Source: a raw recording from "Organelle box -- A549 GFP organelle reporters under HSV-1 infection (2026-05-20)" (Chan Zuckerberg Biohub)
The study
Live A549 human lung adenocarcinoma cells, each well carrying one GFP-tagged organelle marker, were left uninfected or given mCherry-tagged herpes simplex virus 1 (HSV-1) at MOI 3 and imaged on a spinning-disk confocal.

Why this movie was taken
It is one of 16 infected fields of well C5 with this marker; 9 uninfected fields (well D5) are the control. It was not chosen for what it shows and may be uneventful. Four panels of one field: top left, GFP-tagged RAB11A (recycling endosomes), maximum projection that may not span the cells' whole depth; top right, label-free phase, one plane; bottom left, the virus's mCherry, which fills infected cells, one plane; bottom right, Hoechst (DNA), one plane. 8 frames, at 0, 3, 6, 9, 12, 15, 18 and 21 h after virus was added; 0.349 µm per pixel. Cells can move, divide or detach unseen between frames. Fluorescence has fixed contrast and gamma 0.7; the brightest parts can saturate. Bleaching, drift and focus are not corrected. Fields of one well may overlap and are not independent replicates.

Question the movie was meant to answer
Do the RAB11A signal, cell shape, nuclei and viral mCherry change over 21 h after HSV-1 is added, and if so when and in which cells?

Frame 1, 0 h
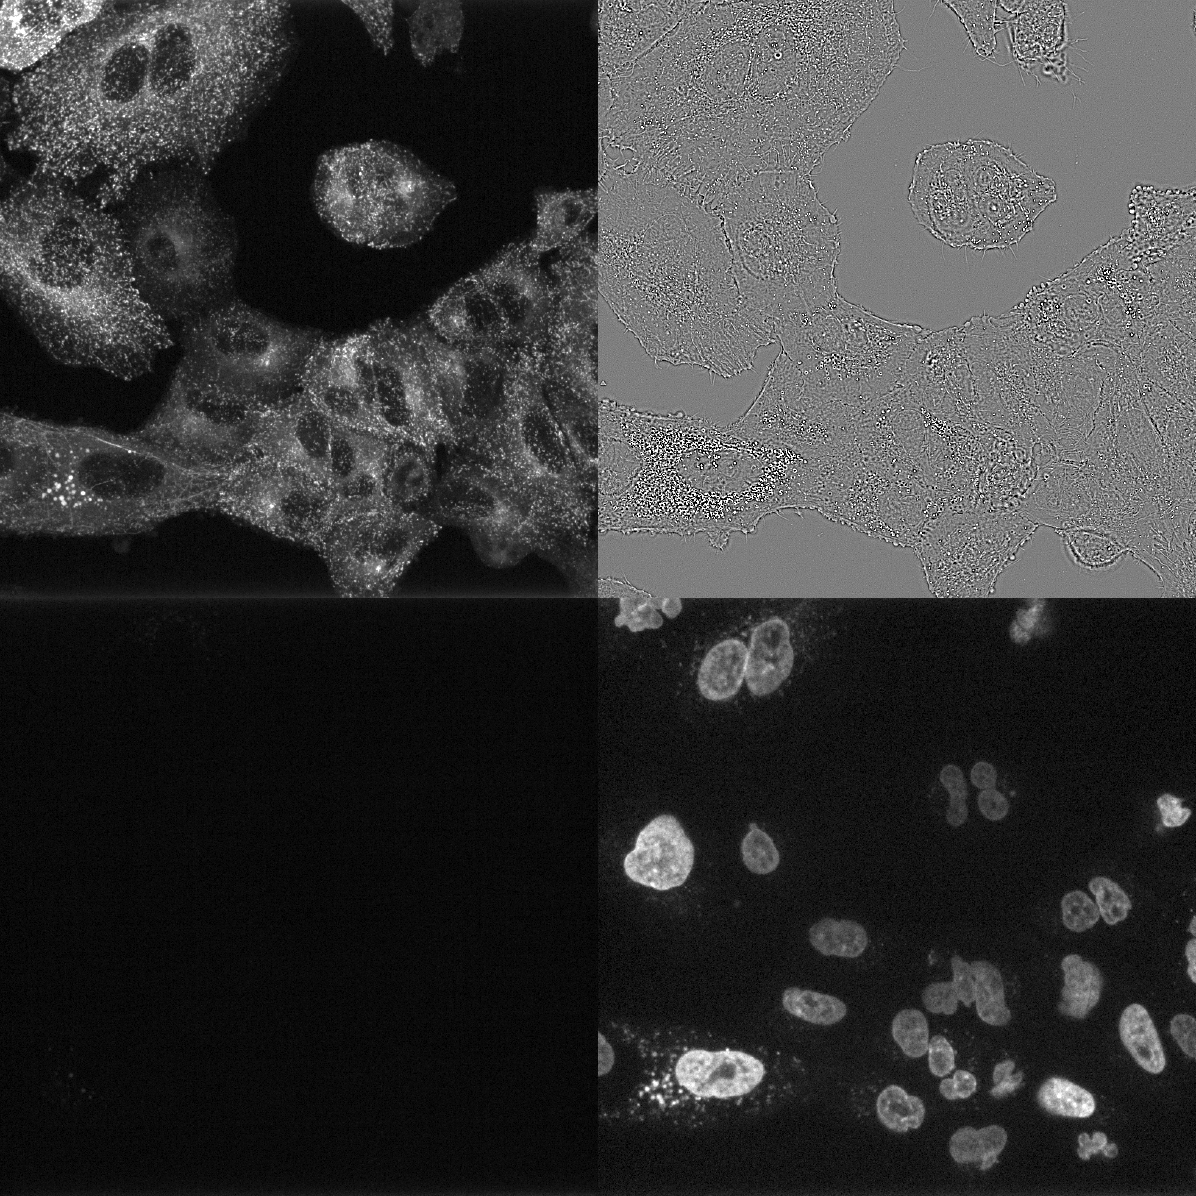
These A549 lung epithelial cells continually take up plasma-membrane proteins and return them to the surface, partly through recycling endosomes carrying the GTPase RAB11A. In most cells here, RAB11A marks small puncta spread to the cell edge. Several cells also have a denser patch beside the nucleus, probably the pericentriolar recycling compartment, where microtubules gather these endosomes. RAB11A brightness differs between neighbours, so each cell is best compared with itself.

HSV-1 delivers its genome to the nucleus, replicates there, and, as known from other work, wraps new capsids in endocytic membranes that depend on RAB11 among other Rabs (PMC8262985). The experiment asks whether this remodels the RAB11A compartment, nuclei and cell shape.

No cell yet shows cell-filling viral mCherry, as expected before viral genes have been expressed. The cells are flat and spread, mostly joined in an island, with one isolated cell in the gap. Their DNA is textured, without an obvious cleared interior, but several nuclei are lobed or fragmented and some cells appear multinucleate, so those shapes predate any viral effect. One large granular cell at the island's edge has bright RAB11A-channel blobs, cytoplasmic Hoechst spots and faint mCherry-channel specks in the same region, and the large binucleate cell has similar faint mCherry-channel specks. These are probably autofluorescent or dye-accumulating lysosomes rather than infection.

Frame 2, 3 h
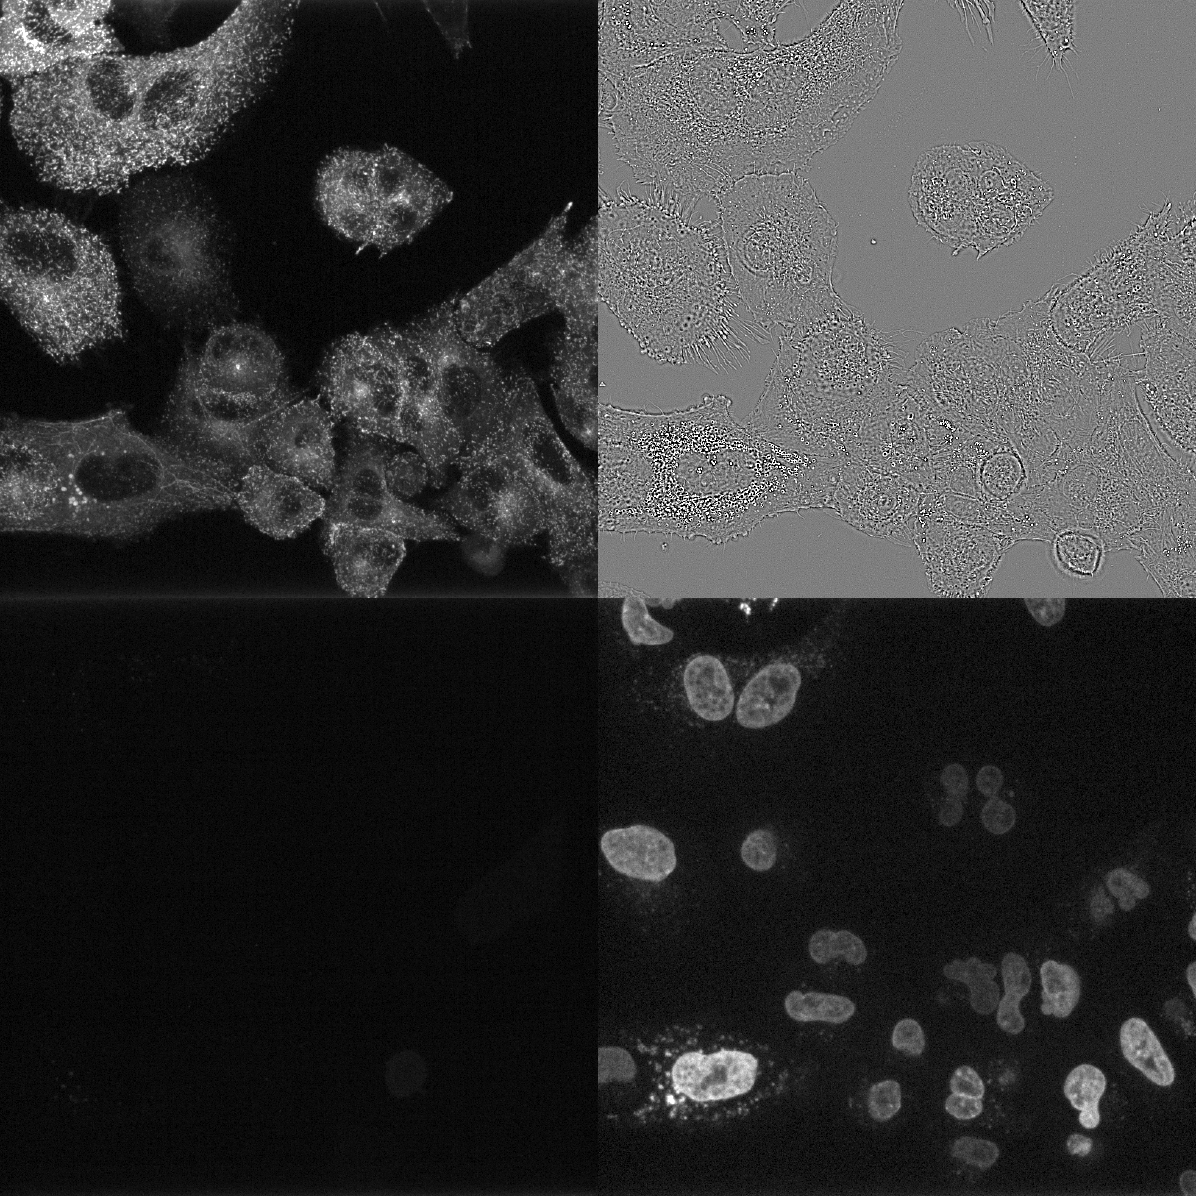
Viral gene expression may be starting in a minority of cells. A very faint, diffuse mCherry signal now fills a spread cell at the island's free edge, near the isolated cell, and a rounded cell within the lower island; a third small cell at the lower edge is borderline. In another mCherry-reporter HSV-1 infection most cells switched on between 100 and 300 minutes (PMC5671993), so this is plausible, but the signal is barely above background. The rounded cell was already a small, dim-RAB11A cell with a fragmented nucleus, so it may instead be dying and autofluorescent.

Cells are also beginning to withdraw: they cover about 54% of the field, down from 64%, whereas uninfected fields gain cover over the same interval. The large cell at the left has drawn in its margin, leaving retraction fibres and a wider gap, and a small cell at the lower edge has rounded up around compact DNA. Neither shows clear mCherry, so ordinary motility, division or stress could still explain them individually.

RAB11A endosomes remain punctate in most cells, without a shared redistribution. One cell near the island's centre now has a sharper juxtanuclear focus, but lacks visible mCherry. Nuclei keep their textured chromatin.

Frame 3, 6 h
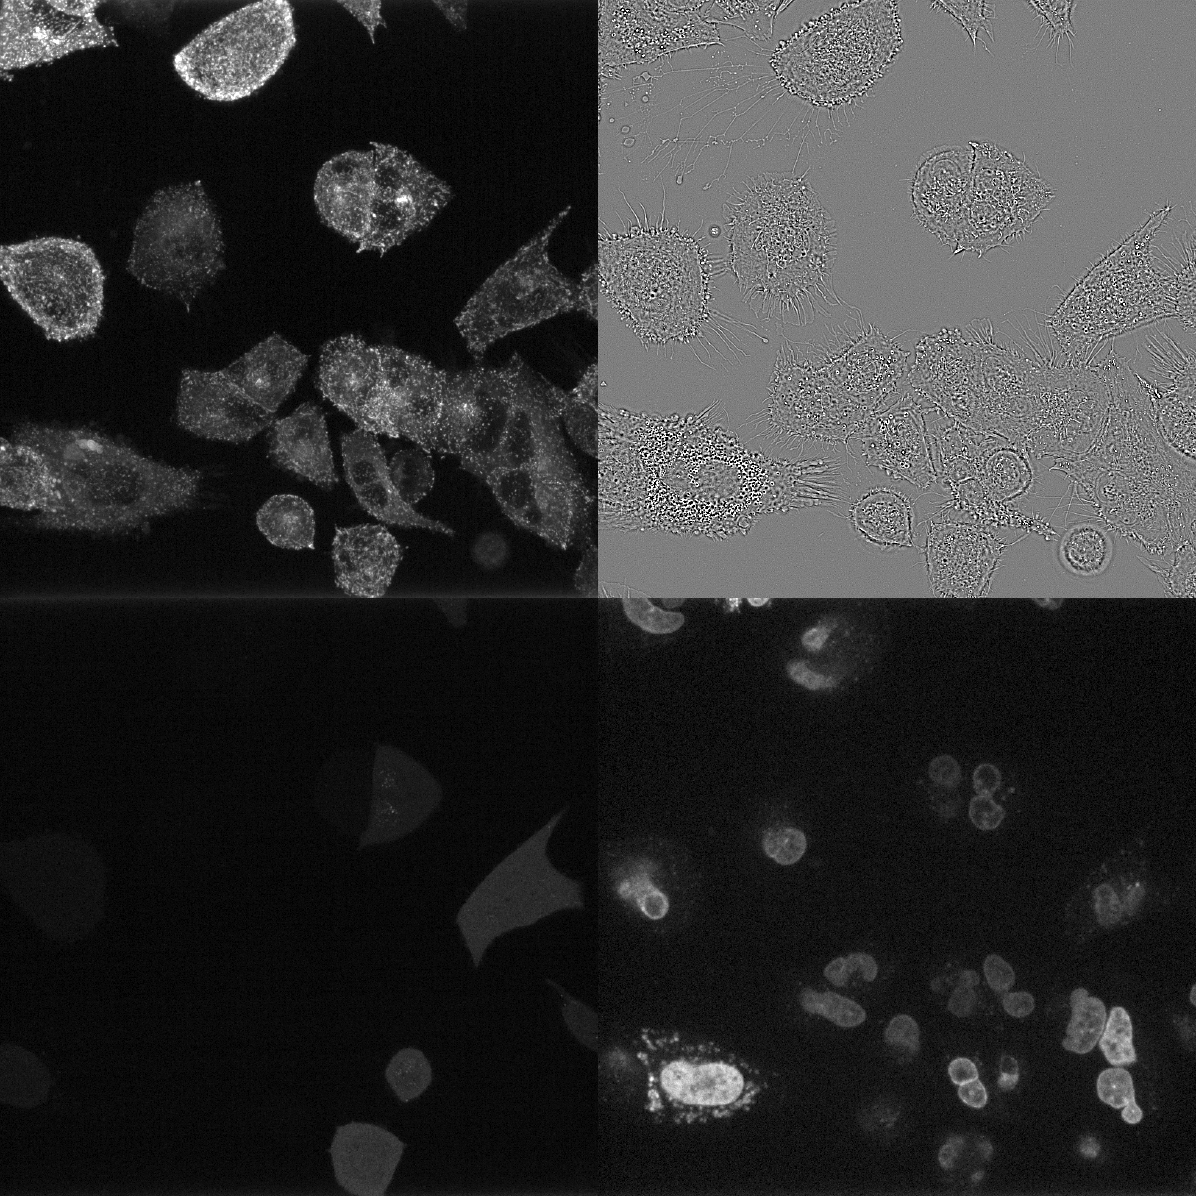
Viral gene expression is now clear but uneven. mCherry has risen in both cells that were faint at 3 h, which favours infection over autofluorescence in the rounded one. It also fills a small cell at the lower edge, a cell at the right margin and, weakly, the contracted left cell and a cell entering at the left edge. The "isolated cell" is really two abutting cells: the right one is clearly positive, the left barely so.

Cells have pulled in across the field, to about 38% cover. The large upper binucleate cell has contracted, leaving long retraction fibres, and gaps have opened in the island. Some contracting cells have no mCherry and the upper cell only a trace, so retraction may precede reporter detection or reflect general stress. Uninfected fields keep spreading over these hours, which ties the retraction to the infected well.

Hoechst now outlines the rims of several nuclei, including the positive cell of the pair and a spindle-shaped, mCherry-negative cell. Expanding viral replication compartments could push chromatin outward, though rounding also shifts nuclei out of focus and the nuclei as a group are not yet more rimmed than at 0 h. RAB11A remains punctate. It is brighter at the margin of the contracted left cell and beside the nuclei in the pair's positive cell, but thickening could contribute to both.

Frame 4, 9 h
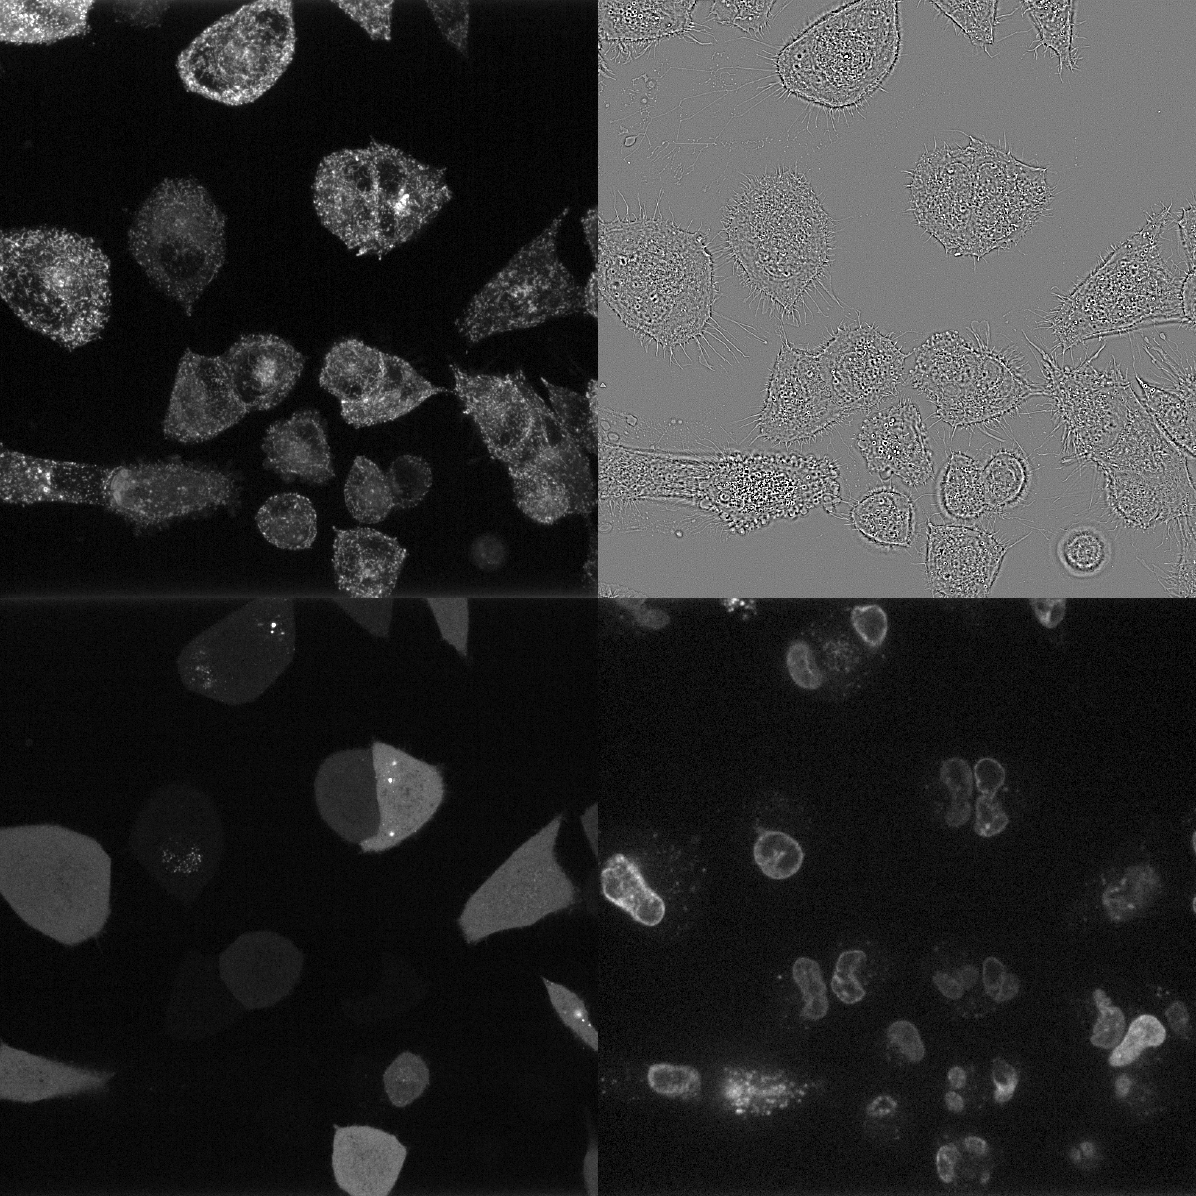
Viral gene expression has accelerated and spread to most contracted cells. mCherry rises strongly in the positive cell of the pair and the left cell, while its partner and the large upper binucleate cell strengthen but stay weak. The upper cell pulled in while its reporter was at most a trace, so retraction can precede clear expression; likewise the spindle-shaped cell has now rounded up with no more than a trace of mCherry.

mCherry puncta overlie nuclei in the upper cell and the dim oval cell, and the right-margin cell carries one large bright spot. The upper cell's puncta far outshine the faint lysosome-like specks it had at the start. In the positive cell of the pair, the fine nuclear specks seen at 6 h have given way to a few brighter spots. These may be viral assemblies coalescing in or on the nucleus. More nuclei now show DNA-rich rims, consistent with replication compartments displacing chromatin.

RAB11A endosomes gather more densely beside the nucleus in the pair's positive cell and in a weakly positive island cell. In the elongated positive cell at the left edge, some RAB11A structures are coarse and ring-like, probably swollen endosomes. The island has split, and the granular cell has moved but shows no clear mCherry.

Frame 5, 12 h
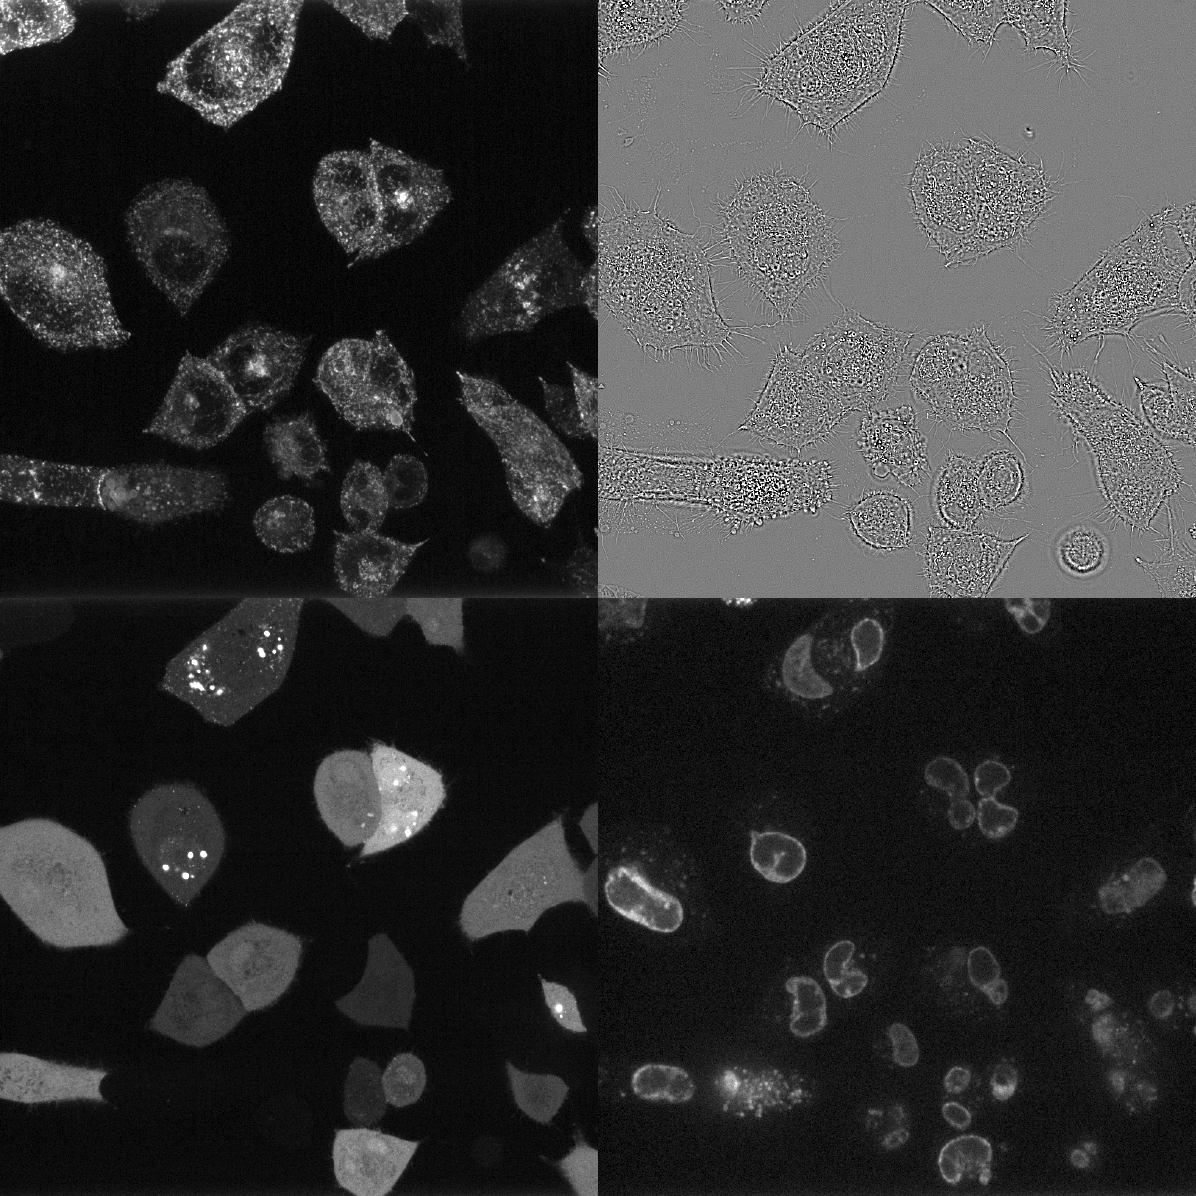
Most infected cells are now deep in viral gene expression, and new cells keep switching on. mCherry rises sharply in the pair's left partner and in two abutting island cells, and now clearly fills a crescent-shaped island cell, the former spindle cell and a small right-hand cell. The granular cell shows a barely detectable, cell-shaped signal that could be weak expression or autofluorescence, and a few neighbours remain near background.

In the oval cell, many fine nuclear specks have given way to a few large bright spots, while those over the upper cell's two nuclei have grown. Viral assemblies probably coalesce there, and new faint cytoplasmic specks in both cells could be particles leaving the nucleus. Strongly positive cells such as the left one lack such spots, so diffuse signal and assembly don't track each other.

Chromatin rims are sharper around cleared interiors, supporting replication-compartment growth; this is the first time the nuclei as a group are clearly more rimmed than at the start. RAB11A now forms a juxtanuclear focus in the left cell and strengthens in an island cell, while the positive spread cell at the right has coarse clusters. Contraction has largely stalled; the upper and left cells have even re-extended, so rounding is not progressive here.

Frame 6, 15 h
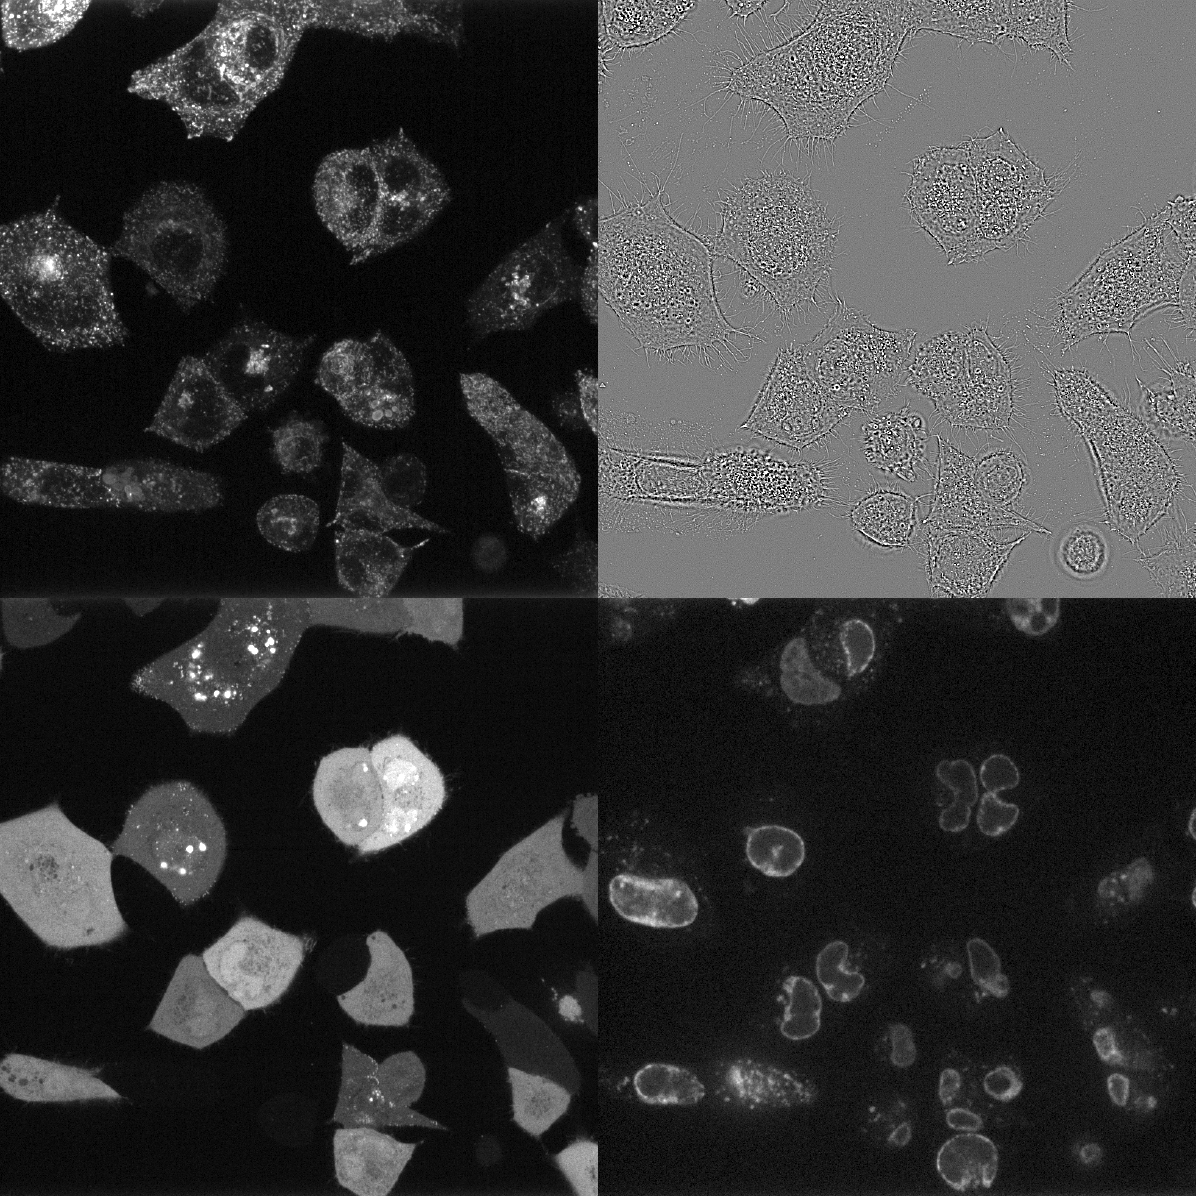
Infected cells now appear to be moving viral products outward. In the upper and oval cells, fine mCherry specks multiply through the cytoplasm and along the margin, clustering at the upper cell's leading tip, while large nuclear spots persist. The former spindle cell, which has spread again, shows puncta lined up against its rounded neighbour. HSV-1 particles accumulate at cell edges and cell contacts in other cultures (PMC10883806), so these could be particles in transit, though release itself isn't visible.

One early-positive cell is probably dying. The right-margin cell has shrunk to a ball about 9 µm across, its nucleus reduced to two small DNA spots and its RAB11A to a dim remnant, with mCherry beads left beside it.

RAB11A membranes condense further beside the nucleus in the left cell and the right of the two abutting island cells, and a focus sharpens in the small right-hand cell that turned on at 12 h. The left and island foci coincide with mottled, mCherry-poor patches, suggesting packed organelles exclude soluble protein. The crescent-shaped cell, now far brighter in mCherry, instead has coarse RAB11A rings, probably swollen endosomes.

The elongated right-hand shape proves to be a chain of three cells: mCherry is bright in the small one already noted, faint in the middle one and barely detectable at the far end. The granular cell's signal stays barely above background.

